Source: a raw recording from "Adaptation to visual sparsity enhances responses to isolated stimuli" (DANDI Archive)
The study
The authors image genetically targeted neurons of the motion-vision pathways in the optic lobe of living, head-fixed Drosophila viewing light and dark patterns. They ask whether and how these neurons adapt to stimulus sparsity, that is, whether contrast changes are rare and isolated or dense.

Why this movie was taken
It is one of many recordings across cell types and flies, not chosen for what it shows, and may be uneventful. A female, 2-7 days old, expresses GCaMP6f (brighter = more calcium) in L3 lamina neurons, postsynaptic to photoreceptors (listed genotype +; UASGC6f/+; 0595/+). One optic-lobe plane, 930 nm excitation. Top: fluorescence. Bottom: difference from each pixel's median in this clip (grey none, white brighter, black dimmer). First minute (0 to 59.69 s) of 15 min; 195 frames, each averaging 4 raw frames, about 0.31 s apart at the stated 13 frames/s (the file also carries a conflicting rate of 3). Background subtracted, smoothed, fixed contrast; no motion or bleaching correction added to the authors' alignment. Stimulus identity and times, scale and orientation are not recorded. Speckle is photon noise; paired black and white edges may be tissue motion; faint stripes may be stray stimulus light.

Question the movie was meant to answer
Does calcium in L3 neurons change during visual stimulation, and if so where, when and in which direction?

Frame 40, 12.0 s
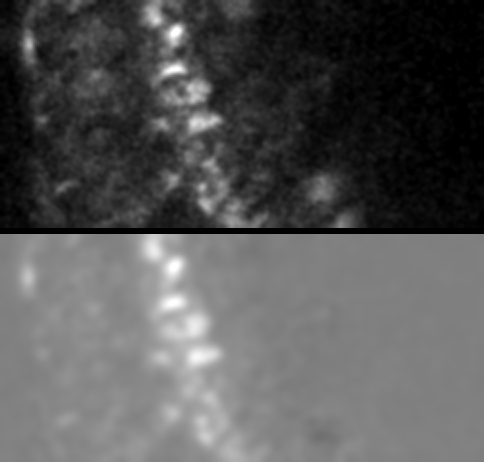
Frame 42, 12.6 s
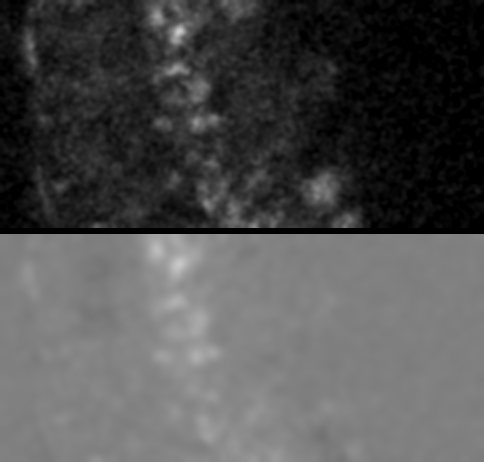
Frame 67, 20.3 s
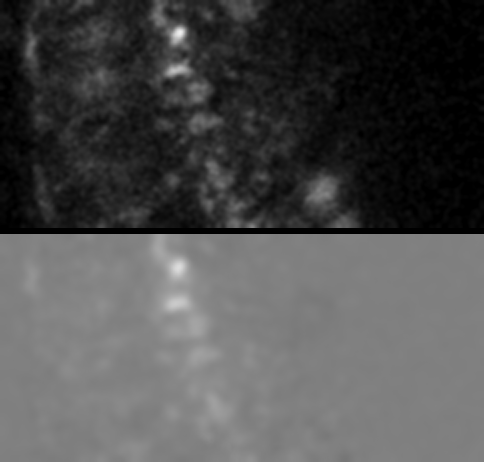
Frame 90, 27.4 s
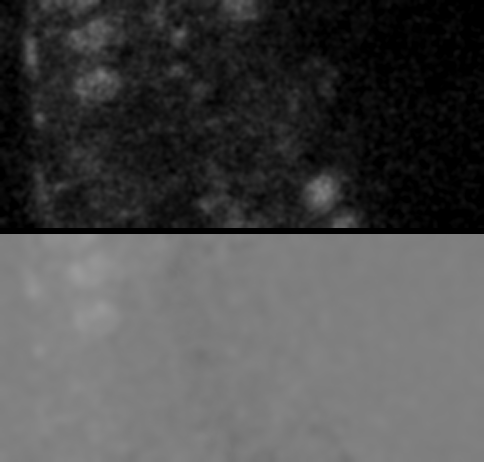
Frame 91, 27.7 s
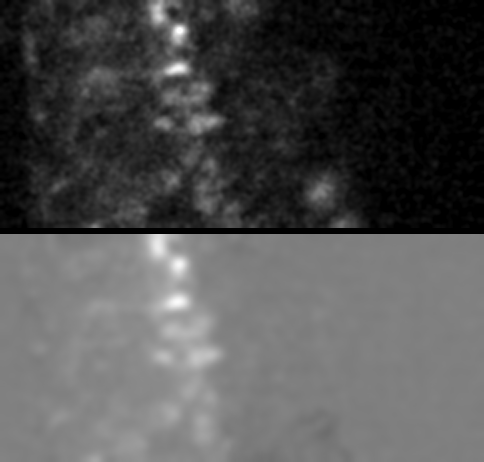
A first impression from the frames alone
Broad profiles dip at light return and then recover in steady light, unlike the terminals. Seen: the lower broad profile falls below its median in lit phases of the flicker (6.8, 12.6, 15.1, 16.9 s), early in the long lit period (22.2 s) and as light returns after the pulses (48.3, 56.0 s). The row is near or above its median at these moments. In steady light the profile becomes visible again (23.7, 25.5, 30.5, 32.3 s), while the row stays low and slowly sinks. It therefore looks biphasic, with a transient dip at brightening, whereas the terminals mostly just empty. Inference: either two compartments of L3 filter the same input differently, with a more transient signal nearer the input and a more sustained one in the terminal, or the profiles belong to another, more transient cell in the driver line. Earlier notes read them simply as L3 compartments that follow the row. This is a visual comparison of contact sheets in one fly, and the pixel median favours the long lit state.

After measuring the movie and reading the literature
Faster, dipping signals beside the L3 terminals
In two of three flies, one broad fluorescent patch beside the L3 nerve endings fell about 20% below its later steady level at a single switch to light and then recovered, while most endings did not dip; which cell the patch belongs to is untested.

Two decisive tests could not be run: labelling to identify the profiles, and averaging light steps over the full 15 min. The clip holds one long light step, so what follows is narrow.

Seen. Stray-light lines in tissue-free pixels date the step to about 21.3-21.8 s, independently of calcium. There the lower broad profile drops 20% below its level at 24-27 s and recovers within about 3 s; same-side tissue is 10% above its own level, and 0 of 16 terminals dip more than 10%. A blind grid finds dips in 3 of 39 windows, all at the broad profiles, and motion correction changes nothing. The lower profile is below its lit level in 6 of 6 flicker troughs, the upper in 4 of 6.

Against this. The same measure in 26 steady-lit windows reaches -17% for the lower and -21% for the upper profile, so the upper dip (-19%) is not above its own fluctuation. After the four pulses the lower profile dips more than 2 SD only once, rises after the first, and falls before the second. The claim of a dip at each return of light is not supported for pulses.

Of two other L3 flies, one has a profile with a 24% dip and 6 of 6 low troughs, but I chose its region from the dip map. In that fly 3 of 25 terminals dip more than 10% and 6 of 25 have all troughs low, and three round profiles across the row have low troughs with little or no step dip. The third fly shows none of 37 grid windows dipping; a wider, pulse-contaminated baseline would make its regions negative.

Untested is the cause. The profiles carry a faster signal: a scaled row explains half their variance but 91% of same-side tissue. They are few and large in this fly, so I prefer another OFF-type cell in the driver line (about 50%) to an L3 compartment (about 20%). Slow terminals remain possible, since a 1-s filter of the broad signal nearly hides the dip.

The nearest opened paper, PMC8967382, reports sustained L3 beside L1 and L2 that go transiently negative as luminance rises. Left as new is only that such a signal sits beside the terminals in a 0595 field. The source paper could not be found; only its record and abstract were read. Its use is a caution: regions drawn off the terminals in this line may mix differently filtered signals.

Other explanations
1. Two L3 compartments, more transient nearer the input (about 20%). For: same response sign, same side of the row as thin processes. Against: few and large, same-side tissue follows the row, no clear case in one fly.

2. One signal, with terminals slower through clearance or indicator (about 15%). For: a 1-s low-pass of the lower profile fits the row with R2 0.84 and nearly removes the dip (+6; +97 observed); some terminals in rec_16123915 do dip. Against: the fit is incomplete and it does not explain why the profiles differ.

3. Spontaneous fluctuation or slow drift at a single step (about 10%). For: null windows reach -17 to -21%. Against: timing at light onset, 6 of 6 troughs in two flies, although a slowly rising baseline could contribute.

4. Stray light, background subtraction or motion (about 5%). Against: local, small shifts, unchanged by motion correction.

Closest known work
Nearest: PMC8967382 (opened, passages). L1 and L2 terminals go transiently negative when luminance steps up; L1 also has a sustained component; L3 is sustained to OFF. Same: these kinetics. Different: separate drivers (MH56 for L3 imaging, 0595 for behaviour), terminals only. Left as new: such a signal seen beside terminals within an L3 (0595) field, source unknown.

PMC8371135 (opened, passages): Tm9 sustained and Tm4 transient to OFF; Tm9 weakly falls to ON. Different cells.

PMC13211874 (opened, passages): biphasic temporal filter in Mi1. Different cell and sign.

PMC7485980 (opened, passages): L2 terminals respond to dark flashes; no L3 compartments.

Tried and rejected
Rejected: motion (dip unchanged after correction); stray light; row at its floor (falls later, 281 to 233 in row3). High-pass copy of the row predicts at most -45 of the -76 units observed. Not excluded: slow terminals, single-step fluctuation.

Processing: projection does not apply (one plane), though out-of-focus light can mix cells; averaging 4 raw frames blurs time to 0.31 s and could blunt but not place a dip at one spot; smoothing and the 8-bit movie reduce precision; the one-minute excerpt gives one long light step, so the dip's reliability is the weak point. My baselines do not use the clip median.

Eight searches on L3, drivers, medulla cells and compartments found no description of these profiles.

